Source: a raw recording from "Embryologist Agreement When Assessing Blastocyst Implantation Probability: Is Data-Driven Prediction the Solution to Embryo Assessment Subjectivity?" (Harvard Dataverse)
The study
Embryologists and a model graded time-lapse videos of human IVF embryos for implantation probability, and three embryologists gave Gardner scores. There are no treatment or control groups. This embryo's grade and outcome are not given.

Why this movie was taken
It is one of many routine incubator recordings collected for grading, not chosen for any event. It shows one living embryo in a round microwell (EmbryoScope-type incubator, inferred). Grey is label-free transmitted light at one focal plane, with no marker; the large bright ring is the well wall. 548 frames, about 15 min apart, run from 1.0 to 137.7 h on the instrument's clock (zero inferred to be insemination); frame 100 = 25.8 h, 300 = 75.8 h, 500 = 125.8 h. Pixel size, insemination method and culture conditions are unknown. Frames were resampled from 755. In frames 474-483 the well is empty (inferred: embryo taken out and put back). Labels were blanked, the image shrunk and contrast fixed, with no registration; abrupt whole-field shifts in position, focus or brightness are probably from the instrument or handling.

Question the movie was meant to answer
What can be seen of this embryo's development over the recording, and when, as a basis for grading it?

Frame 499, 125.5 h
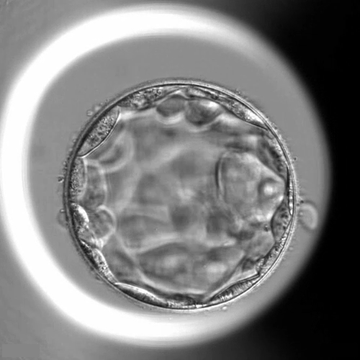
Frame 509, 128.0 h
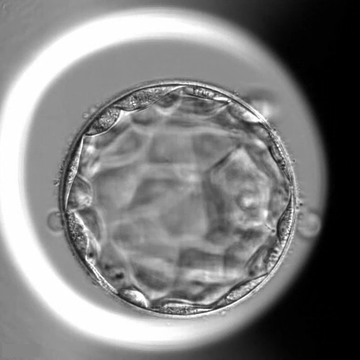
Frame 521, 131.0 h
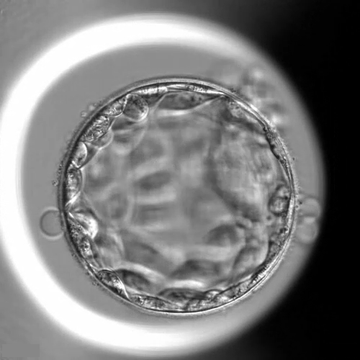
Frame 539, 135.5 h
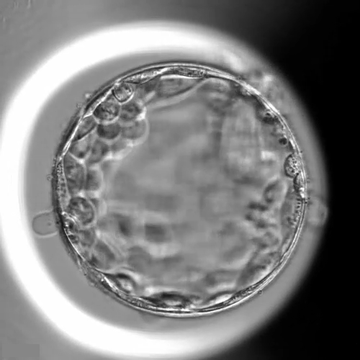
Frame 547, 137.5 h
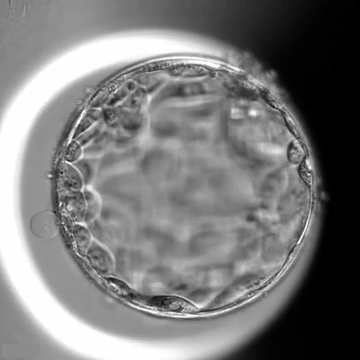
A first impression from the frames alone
Clear vesicles grow and shrink outside an apparently unbroken zona. Seen: bodies appear near the inner cell mass from about 124.0 h, opposite it and at a third site by 125.7-128.0 h; the opposite one becomes a thin-walled sphere, two-lobed at 133.5 h, smaller at 135.5 h and round again at 137.5 h. Inference: trophectoderm may push fluid-filled blebs or shed vesicles through fine channels, giving contact with the outside before hatching. Channels could be natural, left by cumulus processes and opened by thinning, or made during handling. Swelling cumulus remnants remain possible. Three sites make a single injection hole insufficient.

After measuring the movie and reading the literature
Blastocyst grows clear bubbles outside an unbroken-looking shell
Before any visible hatching, one human blastocyst grew clear, roughly cell-sized bubbles at three (perhaps four) fixed spots on the outside of its shell, and at one spot a bubble came loose while a new one swelled in its place.

A blastocyst usually leaves its shell, the zona, by herniating cells through one gap. In this embryo something quieter is seen first. The cause cannot be settled here: there is one focal plane and no label, so no neck, channel or membrane identity could be tested.

What is seen. After return to the well the embryo kept expanding, its fitted radius rising by about a third. Clear bodies then appeared on the outer zona: near the inner cell mass at 123.5-124 h, opposite at 125.0-125.5 h, at the upper right at 125.8 h (never in focus), and faintly below after about 133 h. None was seen at the opposite site in the preceding frames, nor in sampled frames before the well was emptied.

The opposite site is sharp. A smooth sphere grew to about 27 pixels, near 20 um if the egg was 110 um. The first reader thought it became two-lobed and shrank. Instead, at 132.8 h it left its seat and a smaller sphere was already there. Both are present for seven frames; the loose one contains a shifting granule, and its outline is gone at 134.5 h, burst or out of focus. The second grew to about the first one's size. Clear replacement is thus seen at one of four sites. At the inner-cell-mass side a second sphere also arose beside the first and vanished, but it is blurred.

What is inferred. A persistent source at one seat fits a fine channel from the trophectoderm, whose cell boundary abuts the zona nearby. Against this, tiny beads sit beside two seats, so a blebbing cumulus remnant remains possible; the spheres lack granular cytoplasm; the embryo did not contract at release; and handling ended only a few hours before onset. I put the trophectoderm reading at about 60%.

Repeats. None of three other movies shows it. One shows granular herniation through a visible gap. The same kymograph was clean in FVHC_1454 but unusable in NUCV_1397, and both end by the age at which it began here.

Print. PMC7015891, opened, already states that small trophectoderm projections can penetrate the human zona, citing work I could not open; mouse embryos with several small hatching points are also known. What I did not find is a clear sphere coming loose and being replaced. The source paper was not found, and the record is silent. Compression and resampling blur timing but cannot make two overlapping outlines. This is a sound observation in one embryo and, most likely, a new case of a known kind; a focal stack of the same recording would be the next test.

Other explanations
(a) Blebbing or swelling cumulus remnants on the zona, about 25%. For: a bead or remnant lies beside both seats, and successive blebs could come from one dying remnant. Against: the beads themselves do not enlarge, other beads stay unchanged, NUCV_1397 remnants do not swell, and the left sphere appears without a remnant of comparable volume.
(b) Perivitelline fragments or blastocoel fluid leaking through holes made by handling at 119.3-121.5 h, or by injection, about 12%. For: timing; heavy early fragmentation. Against: three or four separate sites; no laser-like gap as in FFDW_73.
(c) Oil droplets, gas or optical/compression artefact, about 3%. Against: hours of smooth growth, lobing, an internal moving granule, two overlapping outlines in consecutive frames.
(d) One left sphere shrinking and re-inflating, as first described: excluded by coexistence in frames 528-534.
(e) Upper-right cluster is a true cellular hernia outside the focal plane: cannot be excluded, and would leave the other sites unexplained.

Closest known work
Nearest opened: PMC7015891. It says IVF/ICSI embryos show two hatching patterns, one being 'small trophectoderm projections penetrating the ZP', citing Kirkegaard 2013, and lists Gonzales 1996 on trophectoderm projections of bovine, equine and human blastocysts; its own data give 71/1,827 (3.89%) mouse blastocysts with multiple hatching sites. Same: small crossings of the zona, several sites. Left as new: clear spheres that come loose and are replaced at the same seat. Kirkegaard and Gonzales could not be opened and may already describe this.
PMC5383253 (opened): mouse embryos with multiple small hatching points, excluded from study; cellular hernias.
PMC5911372 (opened): cytoplasm leaves fertilised mouse embryos through a zona breach in pure water; osmotic, single breach.
PMC10310642 (opened): debris left inside the human zona after hatching; not outside.
PMC8356461 (not opened, abstract): debris within the zona.

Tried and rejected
Automatic circle fits of the left sphere failed on overlays in many frames; only visually sound ones are quoted, with the angular caliper and by-eye reading. First embryo fit wrong, redone. Bead tracking jumped between two beads, so landmark stability rests on the kymograph. Collapse at release: not found. Kymograph control: usable in FVHC_1454, unusable in NUCV_1397. Bright area at 85-140 deg in the main kymograph is likely the well wall. Processing: frames are compressed, shrunk and resampled with repeats; this limits fine edges and timing to about 15-30 min, but could not create fixed, growing, overlapping outlines.

